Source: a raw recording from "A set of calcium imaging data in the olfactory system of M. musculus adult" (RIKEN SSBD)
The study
The authors use in vivo two-photon GCaMP imaging in adult mice to compare activity during nasal airflow and during odors at several dilutions, in sensory neuron cell bodies, their axon terminals in olfactory bulb glomeruli, and mitral/tufted cells.

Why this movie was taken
It is one of many recordings, not chosen for what it shows. A tracheotomized mouse with GCaMP3 (brighter when calcium rises) in mitral/tufted cells, probably dendrites in glomeruli (inferred), receives ethyl hexanoate, 1:100 (from the file label), for 12 s. Artificial sniffing, one cycle per 0.6 s (inferred). Stimulus times are not recorded; onset near 55 s is inferred from other trials, which would put the end near 67 s. Both panels show the same 354 x 24 µm strip, 0.66 µm per pixel, enlarged 3x. Top: fluorescence. Bottom: dF/F against the 48-53 s mean, 4 µm blur: black no change, red +30%, yellow +80%, white +150% or more, blue -25%, cyan -50%. There are 291 frames, 0.096 s apart, each the mean of 3 scans, covering 48.0-75.9 s of an 81 s recording. No motion or bleaching correction; detector offset not subtracted.

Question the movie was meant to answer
Does calcium signal in this strip change around the odor exposure, and if so where, when and in which direction?

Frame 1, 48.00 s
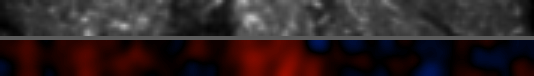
Mitral and tufted cells are the output neurons of the olfactory bulb, and each sends its apical dendrite tuft into a single glomerulus. There it receives glutamate from sensory axons that all express the same odorant receptor, while periglomerular and other local interneurons inhibit or gate that input. Ethyl hexanoate, a fruity ester, should therefore excite glomeruli whose receptors bind it and may suppress others through lateral inhibition. Because the trachea is cut, artificial sniffing sets nasal airflow independently of breathing. Airflow alone can also drive these cells, as many sensory neurons in mice respond to mechanical pressure as well as odor.

The mottled, bright-flecked GCaMP3 texture fits tangled dendrites in several neighbouring glomeruli. The dim gap between two brighter territories is probably a vessel or periglomerular tissue with little labelled dendrite, though the strip is too narrow to outline whole glomeruli.

The system is at rest, about 7 s before the inferred odor onset. Even so, the territory bordering the gap sits roughly 10–15% above its own baseline mean, with the territory across the gap only about 5% up and the rest near zero. This shared elevation across one territory could be sniff-coupled or spontaneous activity in cells of one glomerulus; a single frame cannot separate that from noise or slight tissue movement.

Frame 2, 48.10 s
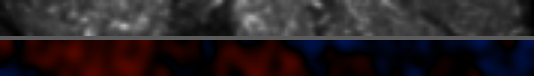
The output neurons remain at rest, with no odor-like response. The territory bordering the gap drops from about 12% to 4% above its mean in 0.1 s, while the territory across the gap stays slightly and more evenly raised, and the rest of the strip stays near or just below baseline. The dendritic texture itself looks essentially the same.

The drop is only about 7% of the total fluorescence. GCaMP3 loses half of an evoked signal in about 0.2 s in cortical neurons (PMC3465963), so falling calcium could produce it if these cells carry ongoing activity at rest. Photon noise or a slight shift of the tissue in depth could do the same, so a shared rise within one glomerulus is still unproven. Sniff-coupled activity is possible: one 0.6 s cycle spans about six frames, so two frames sample only a small part of it. A rise and fall recurring at that period in the same territory would support airflow drive.

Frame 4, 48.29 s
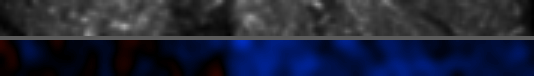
The output neurons are still well ahead of the inferred odor, but their signal is now falling together across much of the strip. The territory bordering the gap, which started highest, goes from slightly raised to roughly 10% below its baseline mean in 0.2 s. The tissue beyond it also drops, more weakly, while the territory across the gap loses its rise and settles near zero. The dendritic flecks stay in place, so there is no obvious sideways movement.

The bordering territory has now fallen steadily over several frames, so photon noise alone, suggested earlier, is a weaker explanation. The drop is probably the falling phase of airflow-coupled calcium, since 0.3 s is about half a sniff cycle and its size is within reach of GCaMP3 decay. Its spread also fits tissue moving slightly in depth with a pulse or breath. Odor-evoked inhibition is unlikely this early. Recovery within about 0.3 s would favour a rhythm, though movement can be rhythmic too.

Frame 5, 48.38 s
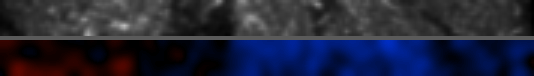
The output neurons are still at rest before the odor, and the two sides of the gap now differ in sign. The bordering territory stays roughly 10% below its baseline mean, and the tissue just beyond the seam deepens to the same level, while the tissue farther out stays about 5% below. The low state has therefore lasted two frames and reached its nearest neighbour later. Across the gap, the part farthest from it climbs back to about 5% above baseline, with patches near 10%, while the part nearest the gap stays near zero.

Opposite signs argue against a field-wide change in illumination and weaken a uniform fall caused by depth movement, though a tilt, or different structures passing through focus, could still produce them. Glomeruli with different receptors can also follow airflow at different phases, so unequal sniff-coupled activity is possible. The rise across the gap is still no larger than its earlier flicker, and the low side has not yet begun the recovery that would point to a rhythm.

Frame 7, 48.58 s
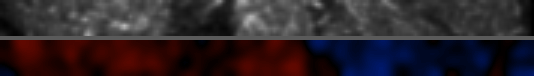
The output neurons in the territory bordering the gap now show the recovery that was missing. In 0.2 s their signal climbs from about 11% below the baseline mean, through near zero, to roughly 7% above it, still well before the inferred odor. The rise stops at the narrow dark seam on this territory's far side. Beyond the seam the tissue stays below baseline, though less deeply, while across the gap the signal becomes evenly and mildly raised.

High at 48.0 s, low by about 0.3–0.4 s and high again by 0.6 s fits one artificial sniff cycle, so airflow-coupled input is now a better candidate, probably strongest in this glomerulus. A seam-limited rise suggests a glomerular border, with neighbours weaker or later in phase. GCaMP3 can follow a rise and fall of this size, but ventilation or pulse movement could also produce a swing. One cycle cannot establish a rhythm.

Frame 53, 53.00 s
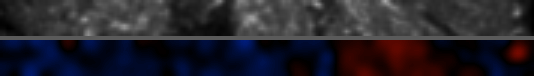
The output neurons are still at rest before the inferred odor, and the territory bordering the gap now has a true rhythm. From 48.7 to 52.8 s it peaks eight times in a row, about every 0.6 s, swinging from roughly 13% below its mean to 17% above it. The last swing runs from −13% at 52.52 s to +9% at 52.81 s, then slightly below zero at 53.00 s. A swing locked to the artificial sniff period is probably airflow-coupled calcium, and mouse sensory axons in about half of glomeruli respond to airflow without added odor (reviewed in PMC13116878). The territory across the gap follows in phase, but less than half as strongly.

Tissue beyond the seam swings weakly and less regularly, 0.1–0.2 s later, as sniff phase can differ between glomeruli. The dendritic texture keeps its place, and its relative contrast changes only a little between peak and trough. GCaMP3 is fast enough to follow the swing. However, the dim gap also ripples by about 3% at the same period, so a small shared part is probably tissue movement. Odor responses will need to outlast or exceed this swing.

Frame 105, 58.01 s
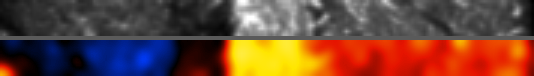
The output neurons on both sides of the gap have responded to what is almost certainly ethyl hexanoate, and by now they have parted ways. Excitation appears first across the gap, at 54.8 s, then in the bordering territory 0.1 s later and beyond the seam 0.2–0.3 s later, fitting one sniff of odor reaching glomeruli of different sensitivity or sniff phase. Across the gap calcium peaks at about 105% above baseline near 55.4 s, then falls smoothly, halving in 0.8 s. The part nearest the gap is below baseline by 57.0 s and 15% below now; the farther part is just below zero.

This fall is slower than GCaMP3 decay, so firing probably wanes over the first sniffs although odor continues. Feedforward or lateral inhibition could cut it off, or sensory neurons could stop firing: at high odor levels strong depolarization can inactivate their sodium channels (PMC6045664).

The bordering territory instead peaks near 130% at 55.8 s and still swings between about 60% and 100% over a sniff cycle. Its calcium stays high between sniffs, as expected if sensory axons release glutamate on each inhalation faster than the indicator decays. Beyond the seam the response reached 95–125% and now spans about 30–70%, peaking 0.1 s later. Movement poorly explains such large, sharply bounded changes, and the same sequence recurs in three repeat recordings.

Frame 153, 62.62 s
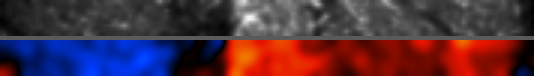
The output neurons are still responding about 7.5 s into the inferred exposure, but their excitation has weakened while suppression across the gap has settled. In the territory bordering the gap, GCaMP3 now swings between roughly 35% and 66% above baseline, still above its pre-odor range. The sniff-locked swing is nearly as large as before, so mainly the sustained calcium between sniffs has fallen. Beyond the seam the signal has dropped further, to about 10–27%, with a smaller swing that still peaks about 0.1 s later.

Adaptation of sensory neurons probably contributes: in mice, glomerular habituation to a 30 s odor arises mainly at the periphery (PMC4585128). GABA and dopamine from local interneurons reducing release from their axons, or fading odor delivery, could look the same.

Across the gap, the part nearest it goes from about 15% to 19–20% below baseline, and the farther part from near zero to about 10–13% below. Both are nearly level from about 60 s, and only a trace of sniff-timed swing remains nearest the gap. The cells there have probably lost ongoing activity, through lateral inhibition or silenced sensory input. Repeat recordings show the same plateau, so a chance depth drift is unlikely.

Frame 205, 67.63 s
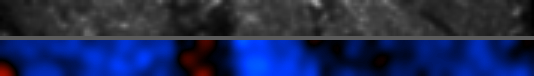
The output neurons have lost their excitation, close to the inferred end of odor at 67 s. Until then the bordering territory kept swinging with each sniff, peaking for the last time near 55% at 66.57 s. GCaMP3 then falls without a further sniff-timed rise, through baseline at about 67.1 s to roughly 23% below it by 67.53 s. This comes about 12 s after the first response, matching a 12 s exposure, and the 0.4 s decay constant is near what the indicator allows, so the input probably stopped abruptly. Beyond the seam the troughs had already reached baseline, and the signal ends about 5–12% below it.

The undershoot suggests that the cells carried ongoing, partly airflow-driven activity before odor and have now lost it. Lingering interneuron inhibition, after-hyperpolarization or reduced sensory release could be responsible.

Across the gap, the suppression was lifting before the odor ended. From about 64 s the part nearest the gap eased from roughly 19% below baseline to 3–15% below, with growing sniff-timed rises. When the excitation collapsed, it sank back to about 19% below by 67.3 s and its rises ceased. Input was therefore probably beginning to reach these cells again, and was then withdrawn.

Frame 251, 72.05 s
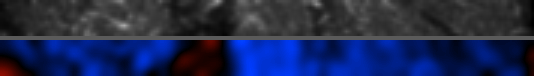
The output neurons have not recovered from the post-odor low, although the inferred odor end is now about 5 s past. GCaMP3 in the territory bordering the gap stays roughly 18–30% below baseline, and no sniff-timed rise approaches its earlier range. Just beyond the seam the signal returned to baseline from about 68 to 70 s, then sank again to 10–15% below; farther out it stays about 6–12% below. Across the gap, the part nearest it held at 20–22% below until about 71.5 s and has just begun to ease, to about 11% below now.

This long outlasts GCaMP3 decay, so the cells probably have less calcium than before odor, having lost ongoing activity. Lingering interneuron inhibition or adapted sensory axons responding less to airflow are plausible. Repeat recordings start again at about the same resting brightness and show the same low, which argues against irreversible bleaching and makes chance depth drift unlikely.

The sniff-period ripple has shrunk to about ±3% in the bordering territory and has almost vanished across the gap. In the dim gap it is as large as before odor, and the bordering territory ripples in step with it. The small residue is therefore probably tissue movement, whereas most of the larger pre-odor swing was probably airflow-driven calcium.

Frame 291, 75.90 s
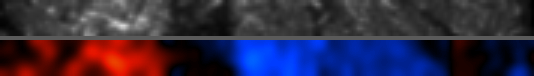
The output neurons across the gap have reversed from suppression to excitation, starting several seconds after the inferred odor end. Near the gap, GCaMP3 climbs from about 11% below baseline at 72.05 s to zero by about 73.5 s, then rises faster from 74.7 s to roughly 20–27% above, peaking at 75.6 s. A curled dendrite leads and becomes brightest, near 40%; the farther part reaches only 10–15%. A small sniff-timed ripple has returned here, so airflow probably drives these cells again.

Release from inhibition with rebound firing, or a delayed off-response, could explain the overshoot; some juxtaglomerular neurons in mice do respond to odor offset (PMC3578271). The same late rise, somewhat smaller, appears at nearly the same time in three repeat recordings, so a chance burst or refocusing is an unlikely cause. The dendrites also hold their position to within about 1 µm. Bleaching cannot account for the reversal.

The odor-excited territory remains about 10–27% below baseline and the tissue just beyond the seam mostly 5–19% below, with the tissue farthest out near zero to 8% below. Recovery is therefore specific to a glomerular territory: the one silenced during the odor recovers first, while the one driven throughout is still low.

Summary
Mitral and tufted cells combine receptor-specific sensory input with local inhibition in each glomerulus, and artificial sniffing paces that input. From 48 to 54 s, the territory bordering the gap swung every 0.6 s between about −13% and +17%, probably mostly from airflow-driven calcium with a small movement part. Odor excited every territory within about 0.3 s, starting across the gap at 54.8 s. Calcium there peaked near +105% at 55.4 s and, nearest the gap, was below baseline by 57 s. The bordering territory peaked near +130% and stayed excited on every sniff, declining to an average near +45%, with a weaker, 0.1 s later response beyond the seam. After a last sniff peak at 66.57 s, about 12 s after onset, excitation collapsed to about −23% by 67.5 s. Across the gap, suppression reached about −20%, lifted partly from 64 s, returned as the odor ended, and eased again from about 71.5 s. It crossed baseline near 73.5 s and reached about +25%, while the bordering territory stayed low.

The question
Yes: calcium signal changes around the exposure, differently by territory. It rises across the whole strip apart from the dim gap at 54.8–55.1 s. Across the gap the rise lasts about 2 s and gives way to some 16 s of suppression, then a late rise. In the bordering territory it lasts the full 12 s or so; beyond the seam it fades to near baseline between sniffs. Both then fall below baseline, briefly interrupted just beyond the seam at 68–70 s. Three repeat recordings show the same sequence, and each starts again at about the same resting brightness, so irreversible bleaching and chance drift are unlikely causes. Stimulus times are still inferred, there is no airflow-only trial, and a depth shift tied to each odor trial is not strictly excluded. The uncorrected detector offset makes the percentages underestimates.

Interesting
1. Brief excitation, then suppression, across the gap while its neighbour stays excited. Feedforward or lateral inhibition could truncate the response; so could sodium-channel inactivation or fast adaptation in strongly driven sensory axons. The sequence is clear and repeats; its cause is uncertain. The return of sniff-timed rises late in the odor suggests input partly recovers. Test with a dilution series, axon-terminal imaging and GABA or dopamine receptor blockers.

2. Late excitation across the gap, exceeding baseline about 7 s after the inferred odor end. Its recurrence in repeats makes a link to the odor trial likely and a chance burst unlikely; rebound and off-response remain guesses. Test with recorded valve times, blank trials, varied odor durations and longer recordings.

3. Sniff-period swings, with a lag of about 0.1 s beyond the seam during odor. Glomeruli may encode odor by phase. The swing shrinks from ±9% to about ±3% after odor in the bordering territory, while the gap's ±3% ripple is unchanged, so movement probably explains only a small part. The post-odor low also suggests that resting cells carry airflow-driven activity which odor removes for seconds. Test by recording airflow, changing sniff rate independently of ventilation, and stopping nasal flow.

